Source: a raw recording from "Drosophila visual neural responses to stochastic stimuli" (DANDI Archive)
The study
The authors image neurons of the motion-detection circuit in the optic lobe of living fruit flies during visual stimulation. They alter ion channel expression in single cell types to ask how the timing of excitatory and inhibitory inputs to the direction-selective T4 and T5 cells sets speed tuning.

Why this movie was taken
It is one of many recordings in the collection, from a female control fly with no manipulation listed (Tm3_GC6f); other flies carry RNAi against the potassium channel slowpoke in Tm3. Tm3 neurons, excitatory medulla inputs to T4, express GCaMP6f, which brightens as calcium rises. Two-photon imaging (930 nm excitation), one fluorescence panel. The clip runs 0 to 59.69 s (195 frames; 4 raw frames averaged per frame), an excerpt of raw frames 7585-8364 of 10105. Times assume 13 Hz; the file's series header says 3 Hz, taken to be an error. The session used visual stimuli, but what was shown during this clip is not stored. Stored frames appear already motion-corrected, so black margins and jumps may occur; no bleaching correction. 1 px smoothing, fixed contrast, gamma 0.9, enlarged 2x. Scale not recorded; the picture may be rotated or mirrored. Horizontal stripes or uniform flicker are probably stray stimulus light. The clip was not chosen for its content and may be uneventful.

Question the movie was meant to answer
Does calcium signal in Tm3 neurons of a control fly change over time during a visual-stimulus session, and if so, where and when?

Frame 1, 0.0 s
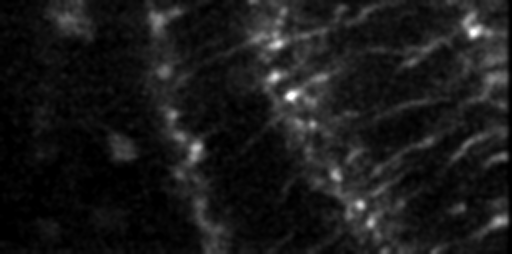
Tm3 neurons are columnar cells of the fly's medulla, repeated once or more per point in visual space. In other work, each takes ON-pathway input largely from L1, whose glutamate release falls as light rises, so Tm3 depolarises to brightening. It then excites T4 dendrites in layer M10 with acetylcholine. T4 compares this fast input with differently timed excitation and inhibition to compute direction. Slowpoke, a calcium-activated potassium channel, should help shape how quickly Tm3 responses end; this control fly has it intact.

The Tm3 array is cut lengthwise here: thin, roughly parallel neurites link two beaded arbor bands and run on to brighter swellings at one edge of the field. The faint rounded patches beyond the outer band are probably cell bodies, which would make the bands arbors in M1 and around M4–M5, and the far swellings the start of the M9–M10 terminals. That assignment is inferred from known Tm3 anatomy.

GCaMP6f is brightest in discrete varicosities and weaker in the connecting neurites and presumed somata. One frame cannot separate resting calcium from indicator expression, arbor thickness or an ongoing response, so this is only the baseline against which a brightening in particular columns or layers can be judged.

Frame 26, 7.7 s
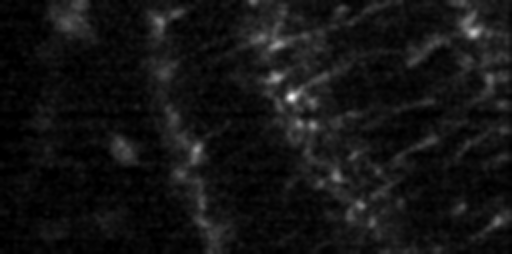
The Tm3 arbors pass through a shared calcium rise and then fall below where they began. GCaMP6f brightens across both arbor bands and the connecting neurites by 1.2 s, holds with brief dips to about 4.0 s, then drops by nearly half within 1.2 s and stays low at 7.7 s, apart from a slight firming near 6.2–6.5 s. Both bands lose about half their signal, and the neurites and presumed terminals slightly more. Varicosities of many columns dim together; the brightest one in the inner band, probably M4–M5, loses over a third yet remains the brightest.

The presumed soma nearest the outer band dims too, by about a third, but only after the arbors: it is still at full strength when they are falling fastest. That delay argues against a simple loss of excitation light. It fits calcium clearing quickly from thin neurites and slowly from a large cell body. Some neurite segments fade while others sharpen, so a small focal shift may add to the change.

Such synchrony across columns suggests a widespread luminance change: brightening would reduce L1's inhibitory glutamate and depolarise Tm3, and darkening would reverse this. Stripes, probably stray stimulus light, appear at 4.0 s, just before the fall, but they do not reveal the stimulus. The starting frame was therefore not a resting baseline.

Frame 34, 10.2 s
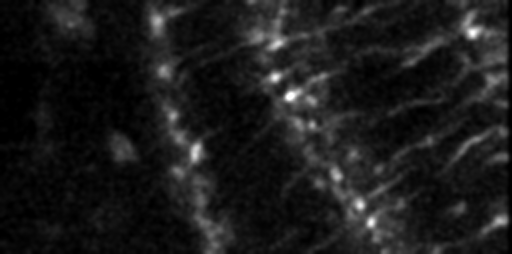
Tm3 calcium dips a little further, then rises again across the array, so the earlier rise was not a one-off. GCaMP6f is lowest around 8.6–8.9 s, when even the varicosity that had stayed bright dims. It starts to recover by 9.2 s and is strong by 9.8 s in inner-band varicosities, especially toward the band's far end, and in neurites leading to the presumed terminals. The outer band brightens most clearly by 10.2 s, but one frame is too little to establish a lag between layers.

The presumed somata do not brighten, so a general gain in excitation or detection is unlikely. Depolarisation probably opens voltage-gated calcium channels in the arbors, where small volumes make the rise large. Sharper neurites leave room for a slight focal contribution.

A field-wide brightening remains a plausible cause. However, the faint stripes are weaker as calcium peaks; if they are stimulus light, higher calcium does not simply track current brightness.

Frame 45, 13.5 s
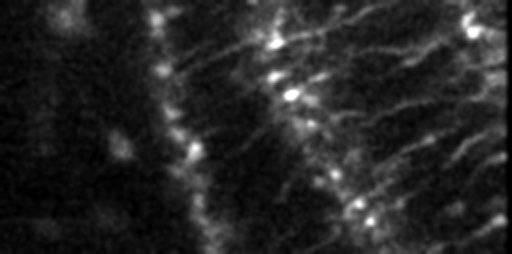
Tm3 calcium stays raised rather than falling back to the earlier trough, and tends to climb. GCaMP6f wobbles from frame to frame around 10.5–11.7 s, but the dark tissue between arbors wobbles with it, so much of this is unsteady stray light rather than separate responses. The gain over 10.2 s is uneven. It is clearest in inner-band varicosities near one end of the array, in parts of the outer band and in one presumed terminal swelling, while the inner band's far end changes least. The presumed soma nearest the outer band also brightens by about a quarter over the plateau, more gradually than the arbors did, as expected if calcium builds up slowly in a larger volume.

GCaMP6f usually decays in under a second or so, so a plateau of more than 3 s implies continuing calcium entry. In other work Tm3 responds transiently to a 5 s light step (PMC6845231), so repeated brightenings, as from moving or flickering patterns, probably explain a climbing plateau better than one steady step. Averaging about 0.3 s per frame would blur such fast responses together.

Around 12.9–13.5 s some neurite segments lengthen while others fade, so a small focal shift probably contributes to the late differences between columns.

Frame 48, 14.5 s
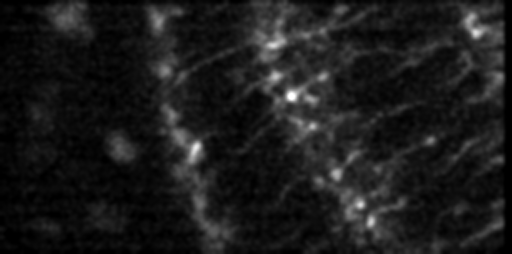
Tm3 calcium now falls across the array, ending the plateau. GCaMP6f dims stepwise from 13.8 to 14.5 s in both arbor bands, and more steeply in the neurites toward the presumed terminals and the terminal swellings themselves. The presumed somata begin to dim as well, but by 14.5 s they have lost proportionally less than the terminals, so the loss is not uniform as a simple drop in excitation would make it. One inner-band varicosity stays bright, which may reflect more indicator or higher local calcium.

A decline over about a second fits reduced calcium entry as the neurons repolarise, with pumps and exchangers clearing calcium while GCaMP6f unbinds it. Slowpoke current could hasten repolarisation, but this movie cannot isolate its part.

Faint stripes return at 14.2–14.5 s, again as calcium falls. That repeat hints at a link to the stimulus cycle, though its sign and cause stay unknown. Between the bands, and near the terminals, a few thin neurites become clearer while most fade, so a small focal shift probably exaggerates some losses.

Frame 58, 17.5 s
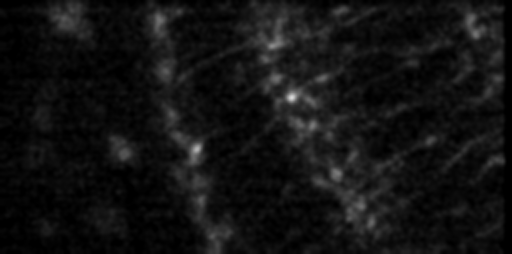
Tm3 calcium keeps falling, makes a brief, partial recovery, then drops again. GCaMP6f dims in both arbor bands by 15.1 s and stays low to about 16.3 s. By 16.6–16.9 s it brightens again in inner-band varicosities, including the one that had stayed bright, in outer-band beads and in some presumed terminal swellings. By 17.5 s these fade together, and the inner band is as dim as at any point in this interval. The two presumed somata nearest the arbors lose about a fifth over the interval, half as much as the inner band, and show little of the brief bump; arbor calcium therefore probably changed rather than overall signal.

The small rise most likely reflects a brief or weak depolarisation, with too little calcium entry to rebuild the earlier plateau. Of the two brightest varicosities at the inner band's far end, one gains clearly and the outermost hardly at all, so columns may have received unequal drive, though a few neurites sharpen or fade independently and focus could contribute. Stripes are strong in the 15.1 s trough but also visible at 16.6 s during recovery, which weakens the suggested link between stripes and falling calcium.

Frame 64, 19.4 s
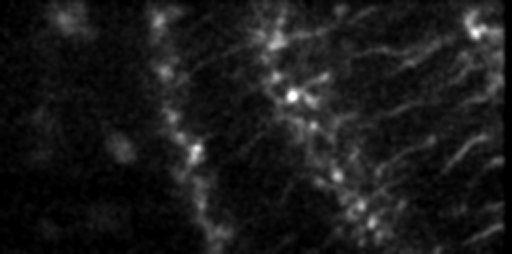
Tm3 calcium stays low until about 18.8 s, then rises quickly across the array. GCaMP6f brightens by 19.1 s and further by 19.4 s in both arbor bands, the connecting neurites and the presumed terminals, while the presumed somata hardly change yet. That fits a shared depolarisation opening calcium channels in the arbors. The terminal swellings brighten strongly, and calcium there would promote acetylcholine release onto T4 if they are M9–M10 endings. Neurites sharpen together this time, so calcium probably dominates over focus.

The timing now suggests a cycle: array-wide rises begin near 9.2 and 19.1 s, and falls near 4.3 and 14 s. Roughly 5 s high and 5 s low fits alternating stimulus and rest epochs, with the small recovery at 16.6 s falling inside a low epoch, though two onsets cannot prove periodicity.

The stripes last through the whole low epoch, small recovery included, and vanish in the same frame as calcium starts to rise. They may therefore mark the low epoch rather than the fall itself.

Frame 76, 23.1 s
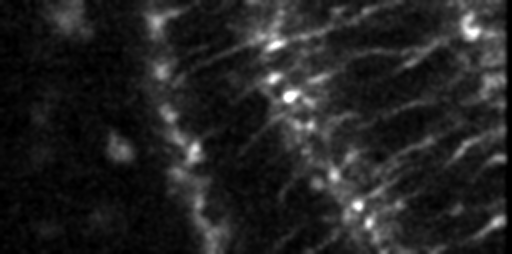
Tm3 neurons hold the new calcium rise as a second plateau, about 4 s long so far. GCaMP6f climbs by 20.0–20.6 s, most clearly in two varicosities at the far end of the inner band, and then stays high there and in the presumed terminals, with a slow further gain across the array by 23.1 s. The plateau's length resembles the first one and strengthens the idea of alternating high and low epochs, though it has not yet ended. Because GCaMP6f would decay within this time, calcium must keep entering, probably through sustained or repeated depolarisations too closely spaced to resolve here. A plateau that creeps upward is the opposite of an adapting response to one light step. If the far swellings are M9–M10 endings, T4 would be receiving prolonged or repeated acetylcholine release.

The presumed soma nearest the outer band now joins in, brightening by about half between 19.4 and 23.1 s, well after the arbors jumped. Its climb through the plateau looks like slow calcium build-up in the cell body. Several neurites also lengthen or sharpen and inner-band varicosities change shape near 23.1 s, so a slight focal shift probably adds to the last local differences.

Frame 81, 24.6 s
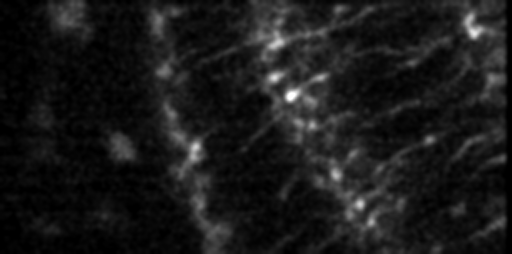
Tm3 calcium falls again across the array, ending the second plateau after about 5 s. GCaMP6f holds through 24.0 s, slips at 24.3 s and is clearly lower by 24.6 s in the presumed terminals, their neurites, both arbor bands and the two bright far-end varicosities of the inner band. The presumed somata, at their brightest near 23.4–24.0 s, also start down by 24.6 s. Somata and arbors now fall by more similar fractions than in the earlier falls, so a small loss of overall signal cannot be excluded here, but calcium clearance after reduced entry remains the best reading. The one persistent inner-band varicosity dims least, perhaps because it holds more indicator or clears calcium more slowly.

The falls now begin near 4.3, 14 and 24.3 s, about 10 s apart. With two rises similarly spaced, this makes an alternating stimulus cycle more likely than spontaneous fluctuation. Faint stripes return at about 24.0 s, just before the fall, supporting the idea that stray stimulus light marks the low epoch. If the far swellings are M9–M10 endings, Tm3 excitation of T4 is probably weakening too.

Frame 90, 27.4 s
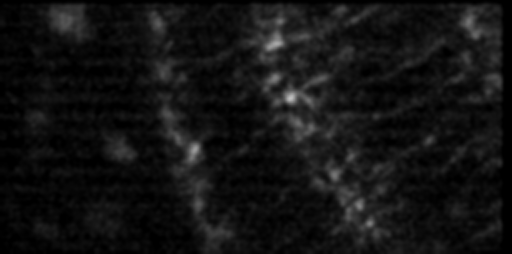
Tm3 calcium continues down to a low level, with only a small, brief recovery. GCaMP6f dims through 25.2–25.5 s in both arbor bands, the connecting neurites and the presumed terminals. It then firms up slightly at 25.8–26.5 s in inner-band varicosities, including the persistently bright one, and fades again by 27.1–27.4 s.

The sequence resembles the previous low epoch, where a partial recovery at 16.6–16.9 s faded by 17.5 s, about 10 s earlier. A weak, stimulus-locked depolarisation, perhaps from a small luminance change within the low epoch, would explain the repeat better than random fluctuation. The bump is modest, though, and two examples are not proof.

The presumed soma nearest the outer band keeps losing signal through this interval, long after the arbors' main drop, and is about a third dimmer by 27.4 s; a cell body that clears calcium slowly would do this. The last step down, at 27.1–27.4 s, is less secure because the brain also shifts slightly and several neurites blur. Stripes persist throughout, including at 26.5 s, which fits their marking the low epoch rather than calcium decline itself.

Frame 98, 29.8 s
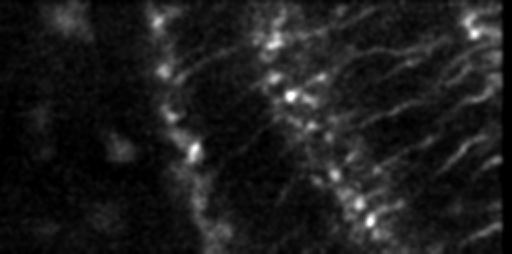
Tm3 neurons enter a third array-wide calcium rise, on the schedule the earlier two predicted. GCaMP6f stays low through 28.6 s, with a slight waver at 28.3 s too small to count, then lifts a little by 28.9–29.2 s and jumps by 29.5–29.8 s in both arbor bands, the connecting neurites and the presumed terminals. The presumed soma nearest the outer band lags, gaining only in the last frame, so calcium entry into depolarised arbors remains the best reading.

Rises now begin near 9.2, 19.1 and 29 s. Three onsets about 10 s apart make stimulus locking much more convincing than spontaneous activity. The stripes are already fading at 28.9 s and gone at 29.2 s, before most of the rise, which fits their marking the low epoch.

Columns may not start together: the far end of the inner band is already bright at 29.5 s, whereas the opposite end of the array, including its terminal swelling, gains more by 29.8 s. A pattern sweeping across neighbouring points in visual space could do this, but one frame's difference and sharpening neurites leave focus or unequal drive possible.

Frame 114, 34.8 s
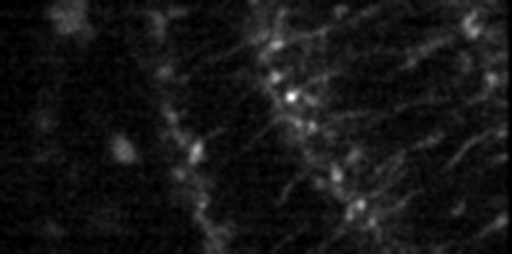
Tm3 neurons complete a third calcium plateau and then lose it together. GCaMP6f stays high through 33.2 s, slips in places by 33.5–33.8 s and is clearly lower by 34.8 s. The plateau is sustained rather than adapting: the outer band ends it about where it began, while the inner band and presumed terminals rise slightly. Brief dips at 30.5 and 31.4 s coincide with darker moments in tissue without arbors. Stray light is thus unsteady here but steady under the stripes, as expected if the display flickers or moves during high epochs and is constant in low ones. Repeated brightenings would then keep Tm3 driven.

Falls now begin near 4.3, 14, 24.3 and 34 s, so both onset and offset repeat at about 10 s, strengthening stimulus locking. The presumed soma nearest the outer band is still bright as the arbors dim, which excludes a general loss of signal and fits its slower calcium.

The outermost far-end varicosity weakens by 33.2–33.8 s, ahead of most neighbours. An earlier offset there would suit a sweeping pattern, but focus could also explain it. Faint stripes return with the low phase.

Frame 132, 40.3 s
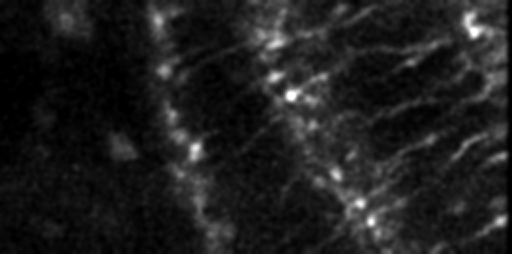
Tm3 neurons run through a fourth low phase and then begin a fourth array-wide calcium rise on schedule. GCaMP6f fades through 36.6 s, firms slightly at 37.5 s, reaches its trough at about 38.8 s, then starts up by 39.4 s and jumps by 40.3 s in both arbor bands, the connecting neurites and the presumed terminals. Rises near 9.2, 19.1, 29 and now 39 s make stimulus locking the clear best explanation, with renewed depolarisation reopening calcium channels.

The weak bump at 37.5 s is another small mid-trough recovery, but it comes roughly 11 s after the last, so its locking to the stimulus stays tentative.

The presumed soma nearest the outer band fades through the trough and is still dim as the arbors approach their peak, starting up only around 40 s. That rules out a general gain and repeats its delay of roughly a second behind the arbors. An outermost inner-band varicosity at the far end leads again at 39.4 s, yet a terminal swelling at the opposite end is also rising, so this weakens the sweeping-pattern idea. Stripes have again faded with the rise.

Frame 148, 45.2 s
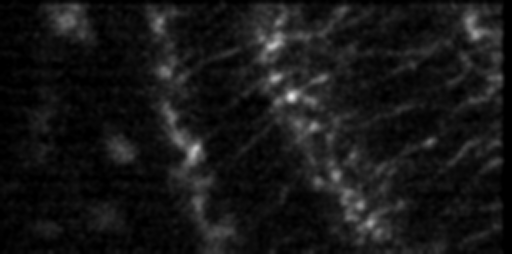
Tm3 neurons sustain their fourth calcium plateau for about 5 s, then lose it on schedule. GCaMP6f sags at 41.2 s in both arbor bands and the neurites, then recovers by 41.8–42.8 s. The tissue between arbors darkens in that same frame, so a flicker of stray light explains part of the dip, though a pause in calcium entry could contribute. Calcium then climbs to 43.7 s, and by 45.2 s it has dropped in the presumed terminals, their neurites and the two far-end inner-band varicosities. The presumed soma nearest the outer band builds up through the plateau and then dims as well, while others hold. The tissue also slides sideways and extra faint somata become visible from about 44.6 s, so a shift in position or focus adds to local losses in this fall.

Falls now recur near 4.3, 14, 24.3, 34 and 44.5 s. Stripes are already back at 44.3 s while terminal swellings remain bright. If they mark stray stimulus light, the visual change comes first and calcium follows, as expected when input ends before the arbors clear calcium and GCaMP6f unbinds it.

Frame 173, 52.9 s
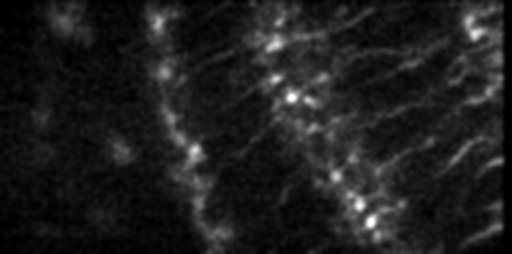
Tm3 neurons reach a deep trough and then enter a fifth array-wide calcium rise on schedule. GCaMP6f falls through 46.5 s to its minimum at 47.7 s, when even the usually persistent inner-band varicosity dims strongly, so that bead is not simply calcium-independent signal. By 49.2 s the presumed terminals, their neurites and inner-band beads are brightening while the outer band has barely moved; by 50.5 s the rise is clear, and it holds to 52.9 s. Renewed depolarisation and continued calcium entry, repeating about every 10 s, remain the best explanation.

This plateau is weaker, about a fifth below the fourth in both bands. The deficit is local: compact far-end varicosities are at least as bright as before, while the other inner-band beads, ring-like arbors and some terminals stay weak. The brain has shifted sideways since the last fall, so a changed optical section probably explains this better than fatigue of the response.

Stripes are strong in the trough and gone during the plateau, again marking the low epoch. No clear mid-trough recovery is evident, which weakens my suggestion that those bumps are stimulus-locked.

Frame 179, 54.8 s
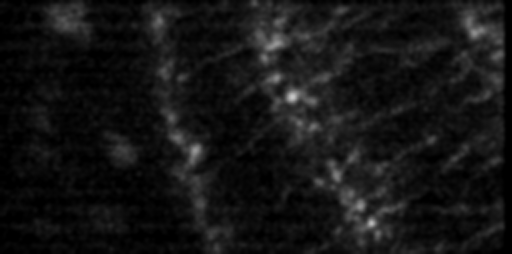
Tm3 neurons hold their fifth calcium plateau to 54.2 s and then lose it quickly and together. After a slight, brief sag at 53.5 s, most inner-band varicosities are bright again at 54.2 s. GCaMP6f then drops at 54.5 s and further by 54.8 s in both arbor bands, the connecting neurites and the presumed terminals. The far-end varicosities and terminals lose most, and the persistent inner-band varicosity falls less steeply. This sixth fall keeps the roughly 10 s spacing, so stimulus locking remains the best explanation.

Stripes reappear at 54.2 s, while the arbors are still bright. As at 44.3 s, the probable visual change precedes the calcium drop, here by about one averaged frame. A fall over roughly half a second fits drive ending, Tm3 repolarising, and calcium clearance plus GCaMP6f unbinding setting the visible decay.

The presumed somata hold through the first step of the fall, at 54.5 s, which excludes a general signal loss. By 54.8 s the one nearest the outer band has begun to dim while another does not.

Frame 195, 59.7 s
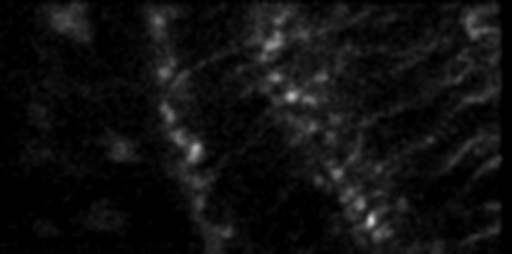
Tm3 neurons pass through another low epoch and begin a sixth array-wide calcium rise on schedule. GCaMP6f keeps fading to about 56.3 s and stays low through 58.8 s, without a convincing mid-trough recovery, so those earlier bumps look even less like part of the stimulus cycle. By 59.7 s it is clearly higher in outer-band beads, the outermost far-end varicosity of the inner band and the neurites nearest the presumed terminals. The outer band joins strongly here, unlike at 49.2 s, so its weak start then was not a fixed lag between layers.

Stripes persist through the trough and vanish with the rise. The background darkens as the arbors brighten, so added stray light cannot explain the gain. The presumed soma nearest the outer band sinks through the trough, losing about a third before it turns up at the very end, while others change little; newly crisp neurites and weak ring-like arbors leave some role for focus.

Six onsets about 10 s apart make repeated, stimulus-driven depolarisation the best explanation, but whether light increments or pattern motion drive it remains unknown.

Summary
Tm3 neurons carry ON signals from the outer medulla to T4. In other work, brightening relieves inhibition from L1; Tm3 depolarises, calcium enters its arbors, and its terminals release acetylcholine. Here GCaMP6f reports the calcium step in two arbor bands (probably M1 and M4–M5), the connecting neurites and presumed M9–M10 terminals.

The clip opens in a high phase, so its first frame is not a resting baseline. Calcium falls from about 4.3 s, then alternates between roughly 5 s high and 5 s low. Rises begin near 9.2, 19.1, 29, 39, 49 and 59 s, and falls near 4.3, 14, 24.3, 34, 44.5 and 54.5 s. Signal drops by about half in the bands and by somewhat more in neurites and terminals, nearly simultaneously across columns. Most plateaus climb slightly rather than decay, implying continued calcium entry, probably through sustained or repeated depolarisation. The clearest presumed soma follows the cycle too, but more slowly; the faintest ones barely do. The first four troughs and plateaus show no steady decline, so bleaching is minor. The fifth plateau is about a fifth weaker after the tissue shifts near 45 s, which points to a changed optical section.

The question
Yes: calcium signal changes over time, repeatedly and across the array, most clearly in varicosities, neurites and presumed terminals. Rises are best seen at 9.2–10.2, 19.1–19.4, 29.5–29.8 and 39.4–40.3 s; falls at 4.3–5.2, 13.8–14.5, 24.3–24.6 and 54.5–54.8 s. The movie answers where and when fairly clearly, but why only partly. The regular cycle makes stimulus driving likely, yet no stimulus record confirms it. The first fall comes with no detectable sideways movement, so the cycle is not simply motion, but later lateral shifts mean some local differences may be focal. The 10 s period depends on the assumed 13 Hz. One control fly cannot show what slowpoke contributes.

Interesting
1. Tm3 calcium stays high or climbs for about 5 s, although Tm3 responds transiently to a 5 s light step in other work (PMC6845231). Stray light in arbor-free tissue jumps from frame to frame during high epochs but is steady in low ones, so a flickering or moving display may supply repeated brightenings that sum into a plateau. The plateau and the unsteady light are fairly certain; the causal link is a guess. Unaveraged frames aligned to logged stimuli, comparing steps with gratings, would test it.

2. The presumed soma nearest the arbors cycles by about 40%, starts up later than the arbors and climbs and falls over several seconds. Calcium may reach the cell body slowly or clear slowly from its larger volume, so the soma smooths what the arbors do quickly. Its image does not spread when it dims, which argues against defocus. I am moderately sure of the slower course, less of the somatic identity. A membrane marker and paired voltage imaging would help.

3. Stripes, probably stray stimulus light, mark every low epoch. They return while calcium is still high, most clearly at 4.0, 24.0, 44.3 and 54.2 s, and vanish within about a frame of each rise. The lag at the falls probably reflects repolarisation, calcium clearance and indicator kinetics. The association is secure; that it is a steady display between stimuli is tentative. A photodiode trace and a calcium-insensitive fluorophore would separate stimulus, calcium and movement.

